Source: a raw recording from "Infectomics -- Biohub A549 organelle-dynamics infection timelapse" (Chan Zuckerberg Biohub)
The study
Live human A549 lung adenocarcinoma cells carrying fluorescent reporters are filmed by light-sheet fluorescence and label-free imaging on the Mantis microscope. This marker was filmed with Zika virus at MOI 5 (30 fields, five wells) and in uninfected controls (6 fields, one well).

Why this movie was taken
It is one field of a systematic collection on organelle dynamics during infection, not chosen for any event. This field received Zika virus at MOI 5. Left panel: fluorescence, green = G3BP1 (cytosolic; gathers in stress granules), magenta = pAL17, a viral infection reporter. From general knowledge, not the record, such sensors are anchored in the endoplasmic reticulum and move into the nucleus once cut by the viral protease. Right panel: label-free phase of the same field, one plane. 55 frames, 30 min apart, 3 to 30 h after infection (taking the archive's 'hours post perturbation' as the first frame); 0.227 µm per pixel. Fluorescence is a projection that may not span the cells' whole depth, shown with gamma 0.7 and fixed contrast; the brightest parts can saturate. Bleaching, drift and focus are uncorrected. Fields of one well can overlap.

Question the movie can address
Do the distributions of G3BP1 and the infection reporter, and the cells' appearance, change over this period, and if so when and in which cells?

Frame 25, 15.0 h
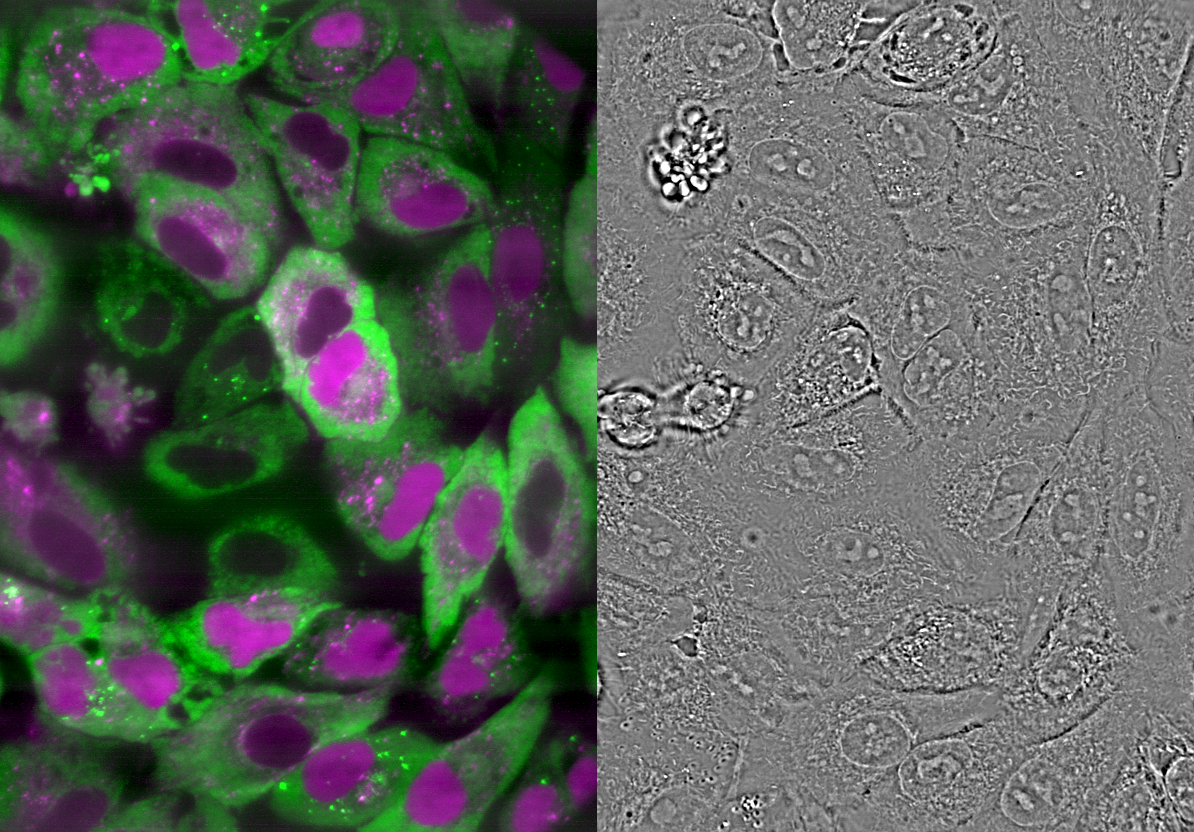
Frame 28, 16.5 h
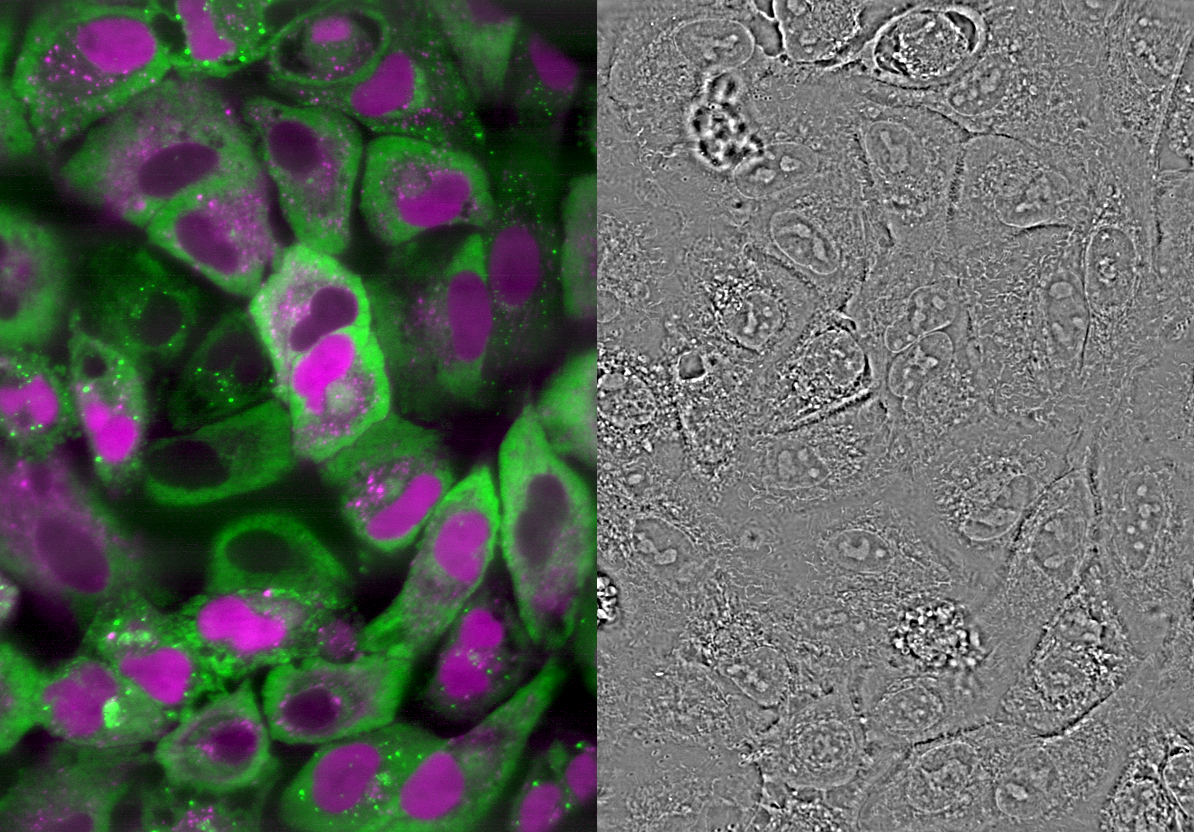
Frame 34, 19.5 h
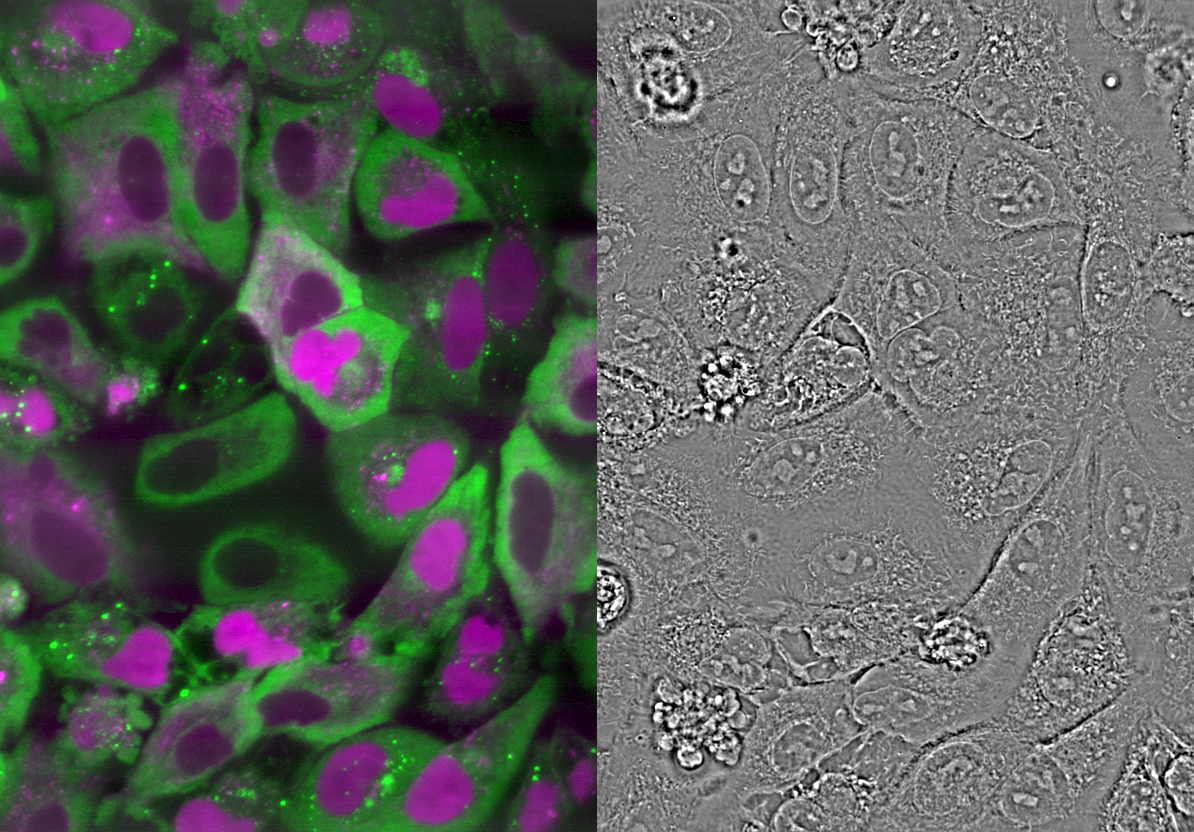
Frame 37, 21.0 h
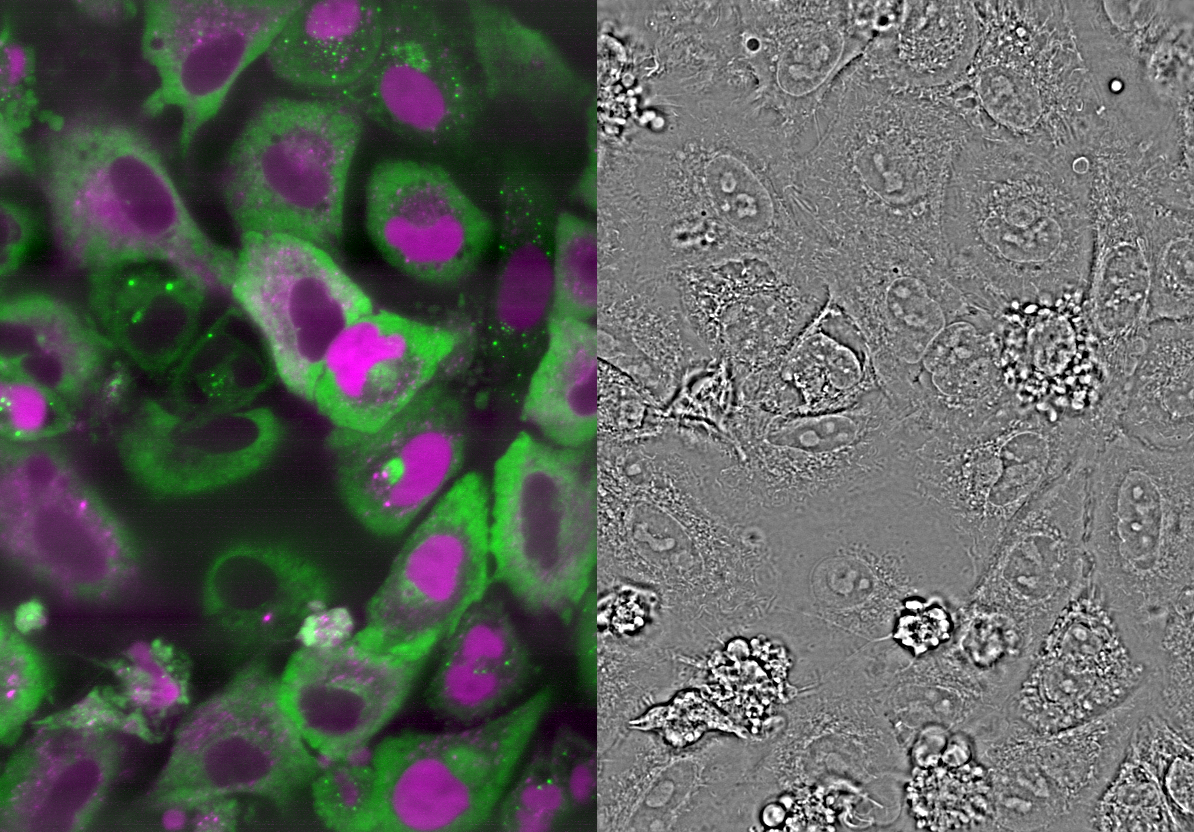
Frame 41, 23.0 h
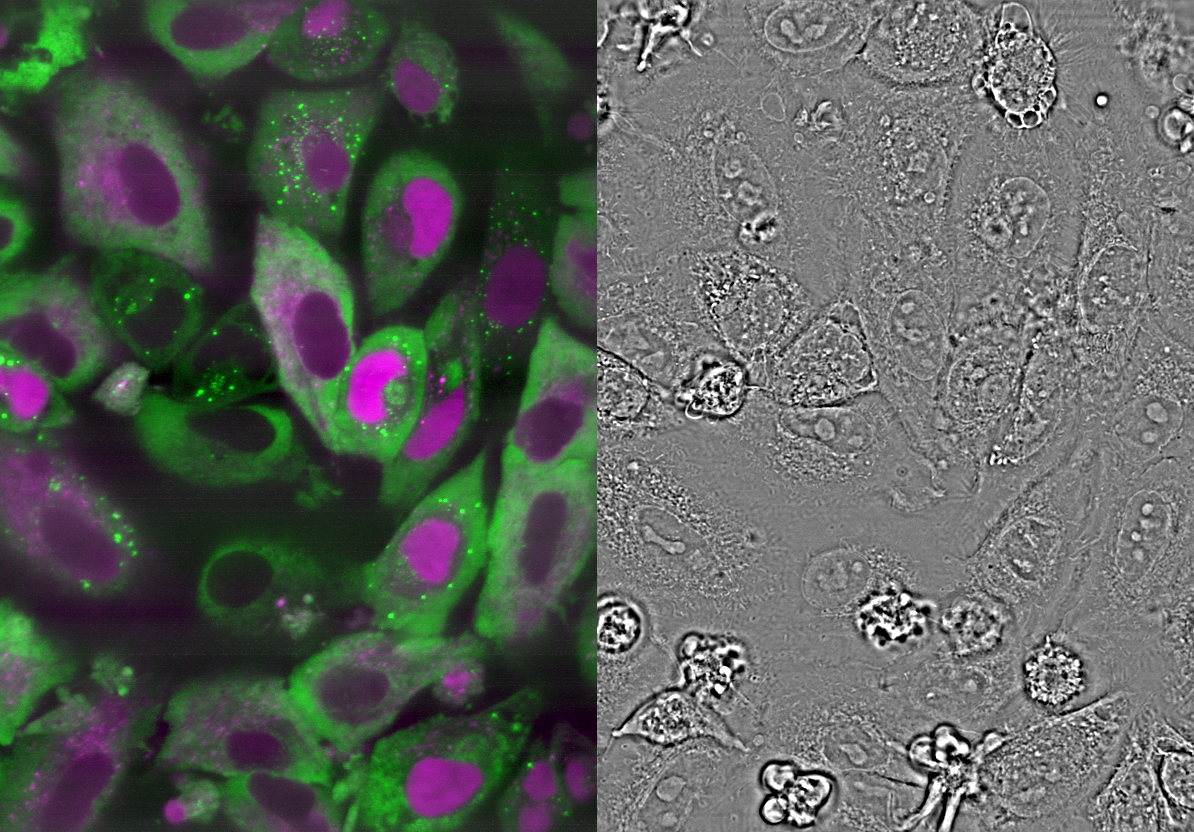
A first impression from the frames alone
A pAL17-bright particle from a dying infected-looking cell appears to pass to its reporter-poor neighbour and travel with it for about 10 h. Seen: from about 14.5 h one bright pAL17 punctum sits at the edge of the pAL17-bright lower cell, on the border with the reporter-poor cell. The lower cell collapses by 20.0 h. At 20.5 h a similar single punctum lies at the margin of the reporter-poor cell, which has almost no pAL17 of its own. It stays there through 30.0 h, shifting in the same direction as that cell's nucleus and ending within its G3BP1-filled cytoplasm. Inference: the neighbour may have engulfed an apoptotic body or membrane fragment, or taken up material at the contact. This is the same cell that shows the G3BP1 pulse at 28.5 h, and the punctum lies slightly closer to the nucleus at that time. Uptake of viral RNA with the particle is therefore an attractive but untested route to late stress. The notes did not track this particle.

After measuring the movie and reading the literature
Dying infected cell leaves a particle with its neighbour
In one case, when an infected-looking cell died, a bright speck of infection reporter like one it had carried was next seen at its living neighbour and stayed with that neighbour for nine and a half hours; whether the neighbour swallowed it could not be tested.

What could not be tested comes first. The movie is a projection, so whether the particle lies inside the neighbour or against its surface cannot be decided; overlap alone could make it look internal. Frames are 30 min apart and the particle cannot be identified in the one frame, 20.0 h, that joins the two halves of the story. It may have left the projected depth or been lost in the corpse, or the two specks may differ. This is one event.

A reporter-rich cell, its nucleus full of reporter as protease cleavage should give (general knowledge; same sensor class in PMC9640912), lies under a neighbour that makes almost none. From 12.5 to 19.5 h a bright speck sits at the donor's upper edge. By 20.0 h the donor is a blebbing corpse, with only dimmer peaks near the expected place. At 20.5 h one bright speck of similar size lies at the neighbour's lower margin, about 2 µm away relative to the neighbour's nucleus, 3.7 µm in the image. Elsewhere in the neighbour red contrast had been at most 19, against 117, but the contact zone was not part of that measurement.

A speck is then present in 20 of 20 frames, 7-14 µm from the neighbour's nucleus, and goes with the cell as it moves right. The donor corpse passes over it and ends 25 µm away. A second corpse moves partly along, so co-travel is evidence and not proof. The best account is one donor body left at the contact and retained by the neighbour, perhaps engulfed.

The suggested consequence fails. At the 28.5 h G3BP1 burst the speck is 13.2 µm from the nucleus, farther than its mean of 10.5, and had been there 8 h. Siblings form granules with no speck seen. Direct infection, in a well given MOI 5, is possible and untested.

By eye, 1 of 3 settings with a reporter-poor cell beside a dying donor shows a gain. The four other movies gave none, in a weak test; the automated count could not separate a cell's own vesicles. Fading resembles that of neighbouring puncta from frame 40 on, so digestion is not shown.

The record is silent and there is no paper. Nearest opened: PMC6400930, uptake of apoptotic bodies by epithelial neighbours. What remains new is one candidate case with a Zika reporter. Its practical use is a caution: a reporter speck in a cell may have come from next door.

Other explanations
1. Particle stuck on or under the recipient. The projection cannot separate this from uptake. For: the recipient spread over the vacated ground. Against, weakly: 9.5 h of co-travel with wandering relative to the nucleus. About 0.25.

2. Recipient's own pAL17 vesicle, or different objects in frames 34 and 36. For: faint puncta in the mother; no match in frame 35; the contact zone was left out of the recipient measurement. Against: nothing above DoG 19 elsewhere in the recipient, against 117 in frame 36. About 0.2.

3. Debris of another corpse or from the medium. For: the second corpse stays 7-16 µm away and moves partly with it. Against: it covers about half the punctum's x shift. About 0.1.

4. Transfer before death by live-cell nibbling, a variant of the main reading. For: until frame 29 the punctum kept a steady offset from the recipient nucleus. Against: the donor hardly moved either. About 0.15.

5. Bleed-through, hot pixel or repeated frame: under 0.02. No matching green object, it moves, and it is in 20 of 20 frames.

6. Particle causes the 28.5 h G3BP1 pulse: not supported. At least 2 reporter-poor siblings in this field form G3BP1 granules with no acquired punctum seen, one more shows a burst in frame 43 or is one of these, and the pulse comes 8 h after the particle appears. The well received Zika at MOI 5, so direct infection is possible.

Likelihoods are judgements and overlap.

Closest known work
NEAREST OPENED: PMC6400930 (passages): in living zebrafish, basal epithelial stem cells engulf apoptotic bodies from dying neighbours, in time-lapse with electron microscopy. Same: a non-professional neighbour acquires fluorescent bodies from a dying cell. Differs: no virus, many events, uptake shown. What is left as new: one candidate event in Zika-exposed A549 cells with a protease reporter, in which uptake is not shown.

PMC8265634 (passages opened): extracellular vesicles from Zika-infected cells transmit infection in SNB-19 cells. Differs: bulk purified vesicles, no particle seen passing from a dying cell.

PMC9640912 (passages opened): an ER-anchored, protease-cleaved, nuclear-translocating flavivirus reporter filmed live. Same class of sensor; passages read describe no transfer.

PMC13181137 (opened for three search words, no match; otherwise abstract): prostate epithelial cells engulf apoptotic neighbours. No infection.

Abstract or title only: PMC10837083 (Salmonella-infected enterocytes taken up by epithelial neighbours); PMC7448217 (airway epithelial cells ingest apoptotic cells); PMC12282190 (apoptotic body-mediated transmission of African swine fever virus in macrophages); PMC6613768 (Zika and stress granules).

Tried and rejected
Fixed-radius tracking lost the punctum in frame 44; hand-picked peaks were used instead. Tile-based drift estimation was noisy (tile spread up to 9 px, as few as 8 of 30 tiles agreeing), so positions relative to the nucleus and to corpses were used. The automated search for red puncta in reporter-poor areas gave no output first; rerun, it returned 150-763 hits per movie, including 199 in the uninfected control, because it also picks up cells' own puncta, so it cannot count transfers. Viewed instead: the D5_0006 cell beside dying donors, no gain through frame 55; the C5_0002 cell, own puncta from frame 1, uninformative; siblings in the main movie, no comparable gain. B6_0006 and the control were viewed only as whole fields. Fading: the punctum's DoG falls from 108 to 61 in frames 40-55 (44%) and punctate red in neighbours from 24.4 to 14.3 (41%); from frame 36 it is 48% against 34%, with frame 36 saturated. Digestion is therefore not shown.

